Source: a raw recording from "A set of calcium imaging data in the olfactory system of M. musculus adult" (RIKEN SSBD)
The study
In vivo two-photon GCaMP imaging of sensory neuron cell bodies, their axon terminals in glomeruli, and mitral/tufted cell dendrites and cell bodies in adult mice. The collection compares activity during nasal airflow (natural breathing, artificial sniffing or continuous flow) and during odors at several dilutions.

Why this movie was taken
It is one odor trial of many, not chosen for what it shows. A living, tracheotomized mouse expresses GCaMP3 (brighter when calcium rises) in mitral/tufted cells, inferred to be dendrites in glomeruli. Odor: "Hex" (hexanoic acid or hexanal) 1:100, read from the file label, for 12 s. Onset at about 55 s is inferred, so the end would be near 67 s; neither is recorded. Artificial sniffing, about 0.6 s per cycle (inferred); no sniff trace. Both panels show the same 306 x 24 µm strip, 0.66 µm per pixel. Top: fluorescence. Bottom: dF/F against the mean of 48-53 s; black no change, red to yellow to white increase, blue to cyan decrease. It is blurred by 4 µm, without offset, motion or bleaching correction, so drift or focus shifts can mimic changes. 288 frames, each the mean of 3 scans, 0.097 s apart, cover 48.0 to 75.9 s of 81 s.

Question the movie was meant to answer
Does mitral/tufted cell fluorescence change around the odor period or with the sniff cycle, and if so where, when and in which direction?

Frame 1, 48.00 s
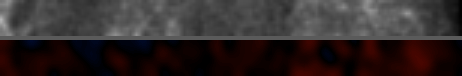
Mitral and tufted cells, the output neurons of the olfactory bulb, are being filmed at rest before odor, probably in their apical dendritic tufts within glomeruli. Each glomerulus collects axons from sensory neurons that share one odorant receptor. Those axons release glutamate onto the tufts, and the resulting depolarization and spikes let calcium in, which brightens GCaMP3. Periglomerular and other local interneurons inhibit the same circuit, so an odor can either raise or lower calcium, depending on the glomerulus. Because the mouse breathes through a tracheal tube, the artificial sniff alone sets nasal airflow. Airflow can itself drive sensory neurons rhythmically, through mechanical sensitivity or background odor, as known from other work. The trial asks which tufts the hexyl odorant recruits or suppresses beyond any such rhythm.

Resting GCaMP3 already outlines uneven neuropil, with two brighter, mottled regions flanking a dimmer stretch; these may be separate glomeruli, but their borders are unclear. Calcium sits near baseline: dF/F is weak and patchy, slightly positive over much of the strip, most clearly in one bright region, and slightly negative in a few spots. That could reflect a sniff phase, spontaneous activity, noise or slight movement; one frame cannot separate them.

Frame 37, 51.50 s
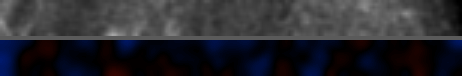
Mitral/tufted tufts remain at rest, with no sustained calcium change, but their calcium already ripples with the sniff. The brighter neuropil near the dark end swings by about ±3% of its fluorescence every 0.6 s or so, and the other bright neuropil follows slightly later and more weakly. The small rise near 51 s is one crest of that ripple rather than a separate bout. Airflow alone probably drives it: in other work respiration-locked bulb activity comes mainly from the mechanical sensitivity of sensory neurons [PMC8007577]. Some sniff-linked movement could add to so small a signal.

Tissue at the opposite end, beyond a dark gap, is the most strongly sniff-modulated: its bright structure swings by about ±14% in raw fluorescence without drifting. It brightens as a whole rather than shifting its edge, so an airflow-driven tuft or cell explains it better than movement alone.

The dimmer stretch stays outside this pattern and makes one brief rise of about 9% near 49.9 s, confined to itself. Such an isolated event suggests that it holds its own dendrites, perhaps of a separate glomerulus.

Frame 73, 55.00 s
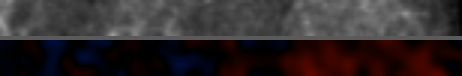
Mitral/tufted tufts in the brighter neuropil near the dark end begin to raise their calcium together. Through 54.9 s they only repeat the resting ripple, with a crest of about +4% near 54.75 s. By 55.00 s, when the ripple should be in a trough, dF/F is instead about +6%, almost continuous across this region and ending close to its border with the dimmer stretch. That border-matched pattern suggests one glomerulus acting as a unit: its tufts share sensory input and, as known from other work, are coupled by glutamate spillover and gap junctions.

The timing fits the inferred odor onset, so this may be the first odor-driven input. The step is only slightly larger than a resting crest, however, so one frame cannot settle it.

The far end keeps its sniff-paced swing, positive near 54.7 s and close to zero at 55.00 s, and the second bright neuropil has not yet risen. A whole-field brightness or focus change would not so readily be confined to one region.

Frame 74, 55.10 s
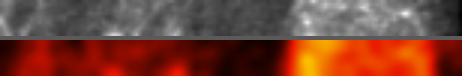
Mitral/tufted tufts in the neuropil near the dark end now fire up together: within one 0.1 s frame, their weak calcium rise becomes by far the largest signal so far, about +45%. Nearly the whole region turns strongly positive in dF/F, with steep edges at the dimmer stretch and the dark tissue, and its raw fluorescence brightens too. This supports one glomerulus acting as a unit, and the weak rise at 55.00 s was probably its leading edge. A synchronous volley from its sensory axons, amplified among the tufts, could drive such a fast step, and GCaMP3 can rise within about 60 ms in beating heart cells [PMC4630588]. Calcium is highest beside the dimmer stretch, perhaps because tuft density or input is greater there.

The dimmer stretch stays near baseline. The other bright neuropil has also begun to rise, to about +17%; its structures stay in place laterally, so calcium probably explains this too, although a change of focus is harder to exclude. Odor is the likeliest trigger, although its onset is only inferred and a single strong sniff response is not excluded.

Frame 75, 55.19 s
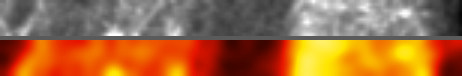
Mitral/tufted tufts in a second territory, the other bright neuropil, are now strongly recruited too. Their rise goes from about +17% at 55.10 s to +46%, nearly the level that the first territory had one frame earlier. Because the second was already rising at 55.10 s, the true lag is probably within one frame (0.1 s). The signal covers nearly the whole region, falling off toward the dimmer stretch and a dark gap at the far end. The raw neuropil brightens with its layout unchanged, which supports calcium. The strongest spots sit on bright structures, perhaps thick dendrites or tufted cell bodies.

The first territory keeps climbing, to about +74%, still highest beside the dimmer stretch. That stretch has risen only a little, which argues against a global brightness artifact; it may be interglomerular tissue or a weakly or later responding glomerulus.

Two glomeruli with different receptors are a likely explanation; each spans roughly 90 µm, a plausible glomerular width. The lag could reflect lower odor sensitivity or weaker input in the second. Near-synchrony suggests one shared inhalation delivered the stimulus.

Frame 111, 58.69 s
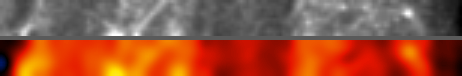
Mitral/tufted tufts in both territories respond in pulses, one about every 0.6 s from the first, as expected if each inhalation delivers fresh odor to the receptors. The pulses fall at the phase where the weak resting ripple had its crests, so odor appears to amplify an airflow-paced rhythm.

The territories also adapt differently. The first peaks near +90% on its first two pulses (55.3 and 55.9 s), then each crest is lower, to about +46% by 58.2 s. The second reaches about +82% by 56.0-56.6 s and still makes crests of 70-80%. Falling crests show that the first territory's decline is not a matter of sniff phase. It probably reflects receptor desensitization, presynaptic inhibition of sensory terminals or periglomerular inhibition; in other work glutamate input to these cells often adapts over successive inhalations [PMC8059884].

The dimmer stretch pulses too, up to about +50% near 56.0 and 56.6 s, and crests later than its neighbours.

The far edge beyond the dark gap rises by about 40% at first, then loses its signal and passes below baseline by about 58.5 s. Odor appears to excite it briefly and then suppress it.

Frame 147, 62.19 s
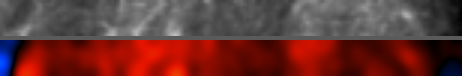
Mitral/tufted tufts in the second territory now adapt as the first did, while pulses continue about every 0.6 s. Its crests fall from about +67% near 58.9 s to +38% near 61.9 s. The first territory has reached a plateau: its crests stay at 36-42%, still strongest beside the dimmer stretch. The two are therefore similar by 62.19 s, and early versus delayed adaptation describes them best.

Because pulses persist in both, sensory input has weakened rather than stopped. Sensory neuron desensitization, presynaptic inhibition of their terminals or local inhibition of the tufts could each contribute. The first territory's steady crests argue against fading odor delivery or bleaching as the main cause.

Tissue beyond the dark gap sinks further, to about a third below its pre-odor fluorescence, and its sniff-paced swing shrinks to less than half of its resting size. Loss of both the level and the rhythm fits suppression of an airflow-driven glomerulus better than drift, because this edge was not drifting before odor. In other work, suppressed mitral/tufted calcium usually goes with reduced glutamate input [PMC8059884], so weaker sensory input is as likely as lateral inhibition. A local focus change is not fully excluded.

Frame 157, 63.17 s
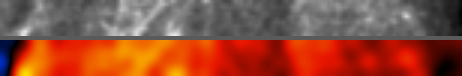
Mitral/tufted tufts in both territories keep pulsing with the sniff, in the rhythm that has run since odor began. In the first territory dF/F is low near 62.2 s, crests near 62.4 s, is low again by 62.8 s and crests near 63.05 s. That is a cycle of about 0.6 s, so each inhalation probably delivers a fresh pulse of receptor input, with partial calcium clearance between pulses.

The first territory leads: it has faded by 62.68 s while the second remains raised, and it recovers clearly by 62.97 s, before the second reaches its strongest level at 63.17 s. The second lags by roughly a tenth of a second in crests and troughs alike. This repeats their order at onset, supporting a glomerulus-specific sniff phase, perhaps set by odor sensitivity or local inhibition.

The second territory's crest at 63.17 s, about +46%, is larger than the two before it, so its adaptation is not strictly progressive. Tissue beyond the dark gap stays suppressed, with only a small sniff-paced swing. Steady layout argues against simple movement as the cause of the pulses.

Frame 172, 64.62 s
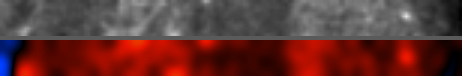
Mitral/tufted tufts in both territories keep cycling their calcium at the sniff rate, as expected if each inhalation renews receptor input. In the first territory dF/F is low at 63.36, 63.94 and 64.62 s, and strong at 63.65 and 64.14-64.33 s, so troughs recur roughly every 0.6 s. The second follows slightly later: it is still raised at 63.36 s, and still comparatively low at 64.14 s, when the first has already recovered; both are strong by 64.33 s. This repeated lag, usually somewhat less than one frame, suggests a glomerulus-specific sniff phase and argues against one shared brightness artifact.

Calcium falls within 0.2-0.3 s after each crest. GCaMP3 can decay this fast: about 0.2 s in beating heart cells [PMC4630588]. Clearance after brief bursts is therefore sufficient, although small sniff-linked movement may add to it.

The dimmer stretch also pulses, with crests of about 29% near 63.8 s and 18% near 64.3 s, slightly after the second territory. Its own late timing is hard to explain as light spilling from its neighbours.

The first territory's crests hold at 35-37%, so it has adapted to a plateau rather than continuing to fade.

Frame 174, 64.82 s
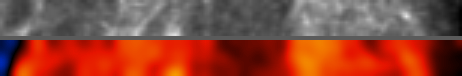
Mitral/tufted tufts start another calcium rise about 0.6 s after the previous one, as expected if the next inhalation delivers fresh odor to the receptors. The first territory climbs steeply from its 64.62 s trough, from about +16% to +31% at 64.72 s and +38% at 64.82 s, again highest beside the dimmer stretch. The second territory is only partly up at 64.72 s and gains more by 64.82 s. Its slower climb repeats the earlier order and probably reflects later or weaker receptor drive, or stronger local inhibition. The dimmer stretch barely rises.

A process along the first territory's border and nearby spots sharpen as the signal rises, while a small bright structure beside the second fades. A small sniff-linked focus shift may therefore enlarge the step. It can hardly be the main cause, because sniffing before odor produced a ripple of only about ±3% here, against about ±10% now, and a shared shift would not stagger the regions.

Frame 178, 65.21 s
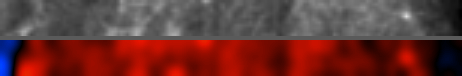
Mitral/tufted tufts complete another calcium pulse. The first territory peaks around 64.82-64.91 s, is already falling by 65.01 s, and is weak by 65.21 s, about 0.6 s after its last trough. The second stays strong through 65.01 s before falling, so it lags in decay as well as in rise. Odor drive probably arrives in bursts with each inhalation, and local inhibition may help end them.

The dimmer stretch, which barely rose in my last note, now takes its turn: its dF/F doubles from about 14% to 30% at 64.91 s, crests near 65.0 s and fades by 65.21 s. Late-recruited dendrites, perhaps of a third glomerulus, are the likelier cause, because this stretch has crested after both neighbours in most pulses and made an isolated rise of its own before odor. Thin oblique processes come into view there in the raw fluorescence as spots in the first territory blur, so a small focus shift may still contribute, but activity in those processes could also make them visible. The orderly sequence of first territory, second territory and dimmer stretch favors glomerulus-specific sniff phases.

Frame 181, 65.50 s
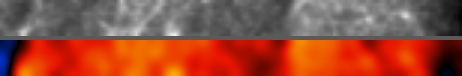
Mitral/tufted tufts start another calcium pulse about 0.6 s after the last, as expected if receptor drive returns with each inhalation while the inferred odor period continues. The first territory again leads: at 65.30 s its dF/F rises beside the dimmer stretch while the second stays low. By 65.40 s the first is strong and the second is partly up; by 65.50 s they are similar. The first climbs over two to three frames, a pace compatible with GCaMP3.

An oblique process in the second territory already looks sharper at 65.30 s, before dF/F climbs around it. Focus change alone therefore explains the delay poorly, which supports a glomerulus-specific lag, probably from later receptor drive or stronger local inhibition. Movement may still inflate amplitudes a little.

The dimmer stretch rises last and least, weakest next to the first territory, so the fluorescence is not simply brightening everywhere at once.

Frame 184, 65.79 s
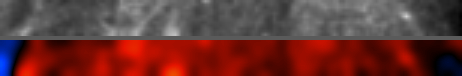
Mitral/tufted tufts in both territories now let the latest calcium pulse decay, as expected if receptor drive falls between inhalations and the calcium is pumped out of the dendrites. The first territory turns down earlier. By 65.60 s most of it has weakened, although its border beside the dimmer stretch holds longest, while the second stays near its 65.50 s level and falls mainly by 65.69 s. Both are low by 65.79 s, about 0.6 s after the last trough, which adds another sniff cycle.

Neither territory fully returns to baseline: they stay about 15% and 20% above it. Residual calcium, or activity that persists between inhalations, probably carries over, most clearly in the second territory and its bright spots.

The oblique process and main bright spots stay in place with only modest softening, so the decay owes little to a focus jump. A decline within 0.2-0.3 s lies within the range reported for GCaMP3 in other cells [PMC4630588].

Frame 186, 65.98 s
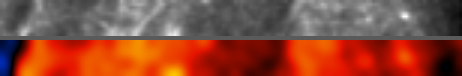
Mitral/tufted tufts in both territories begin another calcium pulse straight from the 65.79 s trough, on the same 0.6 s schedule, so each inhalation probably still brings odor to the receptors within the inferred odor period. This time the two start together: by 65.89 s the first is up mainly beside the dimmer stretch and at its bright spot, while the second is up more evenly. By 65.98 s the second has gained more and become the stronger. The lag of the second territory is therefore not fixed; in this cycle none can be resolved. The second's larger calcium left over from the last pulse may give it a head start.

The dimmer stretch stays low, which argues against general brightening and for input restricted to particular glomeruli. Spots in the first territory sharpen as it rises, and the second's oblique process sharpens by 65.98 s, so a small sniff-linked focus shift may still enlarge both responses.

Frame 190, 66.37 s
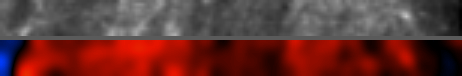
Mitral/tufted tufts finish another calcium pulse: both territories peak near 66.08 s and are low again by 66.37 s. The last four troughs (64.62, 65.21, 65.79 and 66.37 s) are about 0.6 s apart, and this pulse is the nineteenth in an almost unbroken 0.60 s series since 55.1 s. Such regularity fits receptor drive paced by the artificial sniff far better than spontaneous bouts.

The first territory drops sooner and further, with one inner patch nearly at baseline by 66.28 s, while the second stays clearly raised around its oblique process until 66.28 s and keeps more residual calcium. So the two rose almost together but decay differently, perhaps because receptor input lasts longer or local inhibition is weaker in the second.

Between 65.98 and 66.08 s the first territory's brightest spot dims as the surrounding neuropil gains signal, which suggests a small focus shift. The later decline is smoother, with structures mostly in place, so falling calcium probably dominates. It still comes before the inferred odor end, and so reads as an ordinary between-sniff trough.

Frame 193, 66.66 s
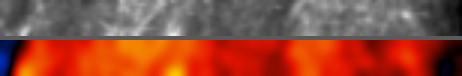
Mitral/tufted tufts begin another calcium pulse from the 66.37 s trough, on the 0.6 s schedule. Fresh receptor drive from the next inhalation is the likeliest cause, perhaps one of the last before the inferred odor end. The first territory leads again: its dF/F rises beside the dimmer stretch at 66.47 s, while the second barely changes, then levels off by 66.57-66.66 s as the second keeps climbing and becomes the stronger. The near-simultaneous start at 65.89 s was therefore one cycle's variation, and a lag of about one frame has returned.

The dimmer stretch stays low until 66.57 s, then rises across its whole width in one frame, from about 9% to 25%, after the first territory has levelled off. It crested late at 65.0 s too, and here the main processes hold their places, so late-recruited dendrites are the more plausible cause. A one-frame step is compatible with GCaMP3, though out-of-focus light or a small focus change could contribute.

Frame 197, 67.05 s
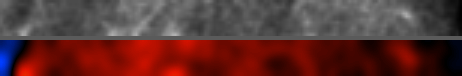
Mitral/tufted tufts let this calcium pulse run down, and the next one does not start on schedule. The first territory holds through 66.76 s, then drops quickly to about +10% by 67.05 s, lower than in any trough between odor pulses, with its bright spot somewhat higher. The second holds longer, still strong at 66.86 s, and keeps more residual calcium, so the order of decay repeats.

Earlier rises began at 64.72, 65.30, 65.89 and 66.47 s, which predicts another near 67.05 s; instead both territories are still falling. That fits receptor drive weakening at the inferred odor end. A slightly delayed sniff is possible, but the pulses have kept a steady pace since onset, so it is the less likely explanation; the next cycle should decide.

The dimmer stretch peaks near 66.86 s, while the first territory is already falling, so spillover light from that neighbour alone explains it poorly. This repeats its usual late timing and supports late-recruited dendrites, although fine oblique texture sharpens there and a small focus change may add to the signal.

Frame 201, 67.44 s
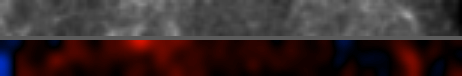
Mitral/tufted tufts miss a whole pulse: the rise due near 67.05 s has still not come by 67.44 s, and calcium in both territories keeps draining. This weakens the delayed-sniff option I left open, and fits receptor drive collapsing at the inferred odor end near 67 s. Sniffing itself probably continues, because the far edge beyond the dark gap still makes a sniff-paced swing, low at 67.05 s and higher near 67.25 s. Airflow without odor therefore drives these two glomeruli only weakly.

The first territory pauses in its fall at 67.05-67.15 s, and its border beside the dimmer stretch, where earlier pulses usually began, brightens slightly for one frame. This is the moment when a pulse was due, so a last weak puff of odor or an airflow response is possible, but it is no larger than the resting ripple. By 67.44 s that territory is near baseline with small negative patches, too weak to call inhibition, except at its persistent bright spot. The second fades more gradually and again keeps more residual calcium. Main structures largely hold their places, so the decline is probably calcium clearance outlasting reduced firing, with GCaMP3's own decay adding to the tail.

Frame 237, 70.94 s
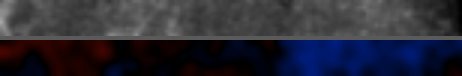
Mitral/tufted tufts in the first territory drop below their pre-odor calcium level and stay there, while the second settles near baseline. By 68.03 s the first is negative almost throughout except at its bright spot, which follows by about 68.4 s; the undershoot then holds near -9% to 70.94 s. It stops close to the border with the dimmer stretch where the odor response stopped. Three other trials at this site show the same drop after odor, so chance focus drift is unlikely. Bleaching across the strip would not spare the second territory. In other work, glomeruli excited by an odor are often suppressed for seconds after it ends [PMC13066794]; adapted sensory neurons, lingering inhibition or reduced excitability could each do this.

The far edge beyond the second territory does the opposite: it recovers from suppression at about 67.7-68.0 s, and its strong sniff-paced swing returns. That timing supports an airflow-driven unit that odor had suppressed, and shows that sniffing continues.

The dimmer stretch makes brief isolated rises of about 7% near 69.0 and 70.3 s, again as if it held its own dendrites.

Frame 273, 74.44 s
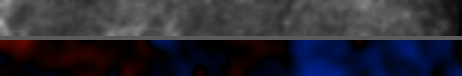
Mitral/tufted tufts in the first territory remain below their pre-odor calcium level, now more than six seconds after the drop began, while the second territory stays close to baseline. The deficit becomes shallower around 73.3-73.9 s, but its part beside the dimmer stretch is clearly negative again by 74.44 s, so recovery is at most partial.

The territory's response to airflow has shrunk as well: its sniff-paced ripple is now about ±1.3%, less than half its pre-odor size, while the second territory's has changed little. Loss of both level and rhythm suggests weaker sensory drive or a lasting brake on this glomerulus, probably adapted sensory terminals or prolonged local inhibition. A brief afterhyperpolarization alone seems too short.

The deficit spreads over bright and dim parts of the neuropil alike, and the resting layout is largely preserved, so slow focus drift explains it poorly. The far edge beyond the dark gap keeps its strong sniff-paced swing near its pre-odor level, so the airflow itself has not weakened.

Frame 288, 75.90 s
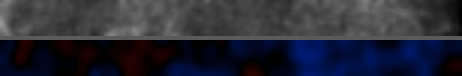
Mitral/tufted tufts in the first territory stay below their pre-odor calcium level to the end of the clip, nearly eight seconds after the drop began. The deficit is about 6-7% on average and negative throughout the sniff cycle, only slightly shallower than at first. Adapted sensory terminals or lasting inhibition could hold resting activity down in this one glomerulus.

The second territory flickers around baseline, weakly positive at 75.22 s and slightly negative at 75.41 s, and the far end swings with it much more strongly. This flicker has the same 0.6 s period as before and during odor, so it is probably the resting response to airflow, with some movement possibly mixed in. Artificial sniffing therefore continues, and without odor it drives these tufts only weakly.

Overall, odor raised calcium in two probable glomeruli in pulses of about 0.6 s, recruited the dimmer stretch more weakly and later, and suppressed the airflow-driven tissue at the far edge after a brief excitation. It left only the first glomerulus with a lasting deficit. Locking to the sniff is strongly supported by the unbroken rhythm, though no sniff trace confirms it.

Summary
Mitral and tufted cells receive glutamate from sensory axons in glomeruli, where local interneurons limit their firing; GCaMP3 reports the resulting calcium. Before the inferred odor onset, their probable dendritic tufts stayed near baseline with a weak ripple (about ±2-3%) every 0.6 s, probably airflow-driven; tissue at the far edge, beyond a dark gap, rippled more strongly. The first territory (near the dark end) began to rise at 55.00 s and jumped at 55.10 s, and the second followed within about a frame. From then on both responded in some twenty pulses about 0.6 s apart, probably from odor renewed by each inhalation. The first territory's crests fell from about +90% to +40% by 58.8 s and then held; the second's stayed near +80% until 57.7 s and fell to about +40% by 61.3-61.9 s. Both therefore adapted, one earlier. The far edge rose briefly, then sank below baseline and largely lost its ripple until odor ended. The pulse due near 67.05 s never came, and calcium drained. The first territory fell below its pre-odor level by about 68 s and stayed there to 75.90 s; the second returned near baseline.

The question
Yes. Fluorescence rose in two probable glomeruli around the inferred odor period (from 55.00-55.19 s), stayed raised until about 67 s, and pulsed with the sniff cycle. The dimmer stretch between them rose less and later. The far edge decreased, from about 58.5 to 67.7 s. The first territory went negative after odor (68.03-75.90 s). Troughs from 55.6 to 66.4 s were 0.60 s apart, the same period and nearly the same phase as the weaker ripples before and after odor. Three other trials of this odor at this site repeat the whole pattern. Locking is thus strongly supported, though no sniff trace confirms it and small rhythmic movement may add to it. The second territory's return to baseline argues against bleaching. One odor cannot establish odor specificity.

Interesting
1. Each region kept its own sniff phase: the second territory crested about 0.07 s after the first and the dimmer stretch about 0.14 s after it, on average, with single cycles varying. Receptor sensitivity or local inhibition may set this. Confidence is moderate to high for the order, low for the cause. Faster imaging with a sniff trace, several concentrations and simultaneous sensory-terminal imaging would test it.

2. The far edge was strongly sniff-modulated at rest, briefly excited, then suppressed in level and rhythm during odor, recovering at 67.7-68.0 s. Lateral inhibition or reduced sensory input could suppress an airflow-driven glomerulus. Confidence is moderate, because only a sliver of it is in view and focus is uncorrected. A wider field, glutamate imaging and local GABA receptor block would decide.

3. Only the first territory clearly kept a lasting deficit in this trial, and its airflow ripple also shrank by more than half. Adapted terminals or prolonged inhibition could do this; other work finds glomeruli excited by an odor suppressed after it [PMC13066794]. Confidence is moderate to high that it is real, low for the mechanism. Sensory-terminal imaging and a calcium-independent reference fluorophore would separate the causes.

4. The dimmer stretch made isolated rises of its own near 49.9, 69.0 and 70.3 s and crested late during odor (65.0 and 66.86 s), so it is probably a separate, weakly driven glomerulus. Confidence is moderate. Volumetric imaging with a structural marker would decide.

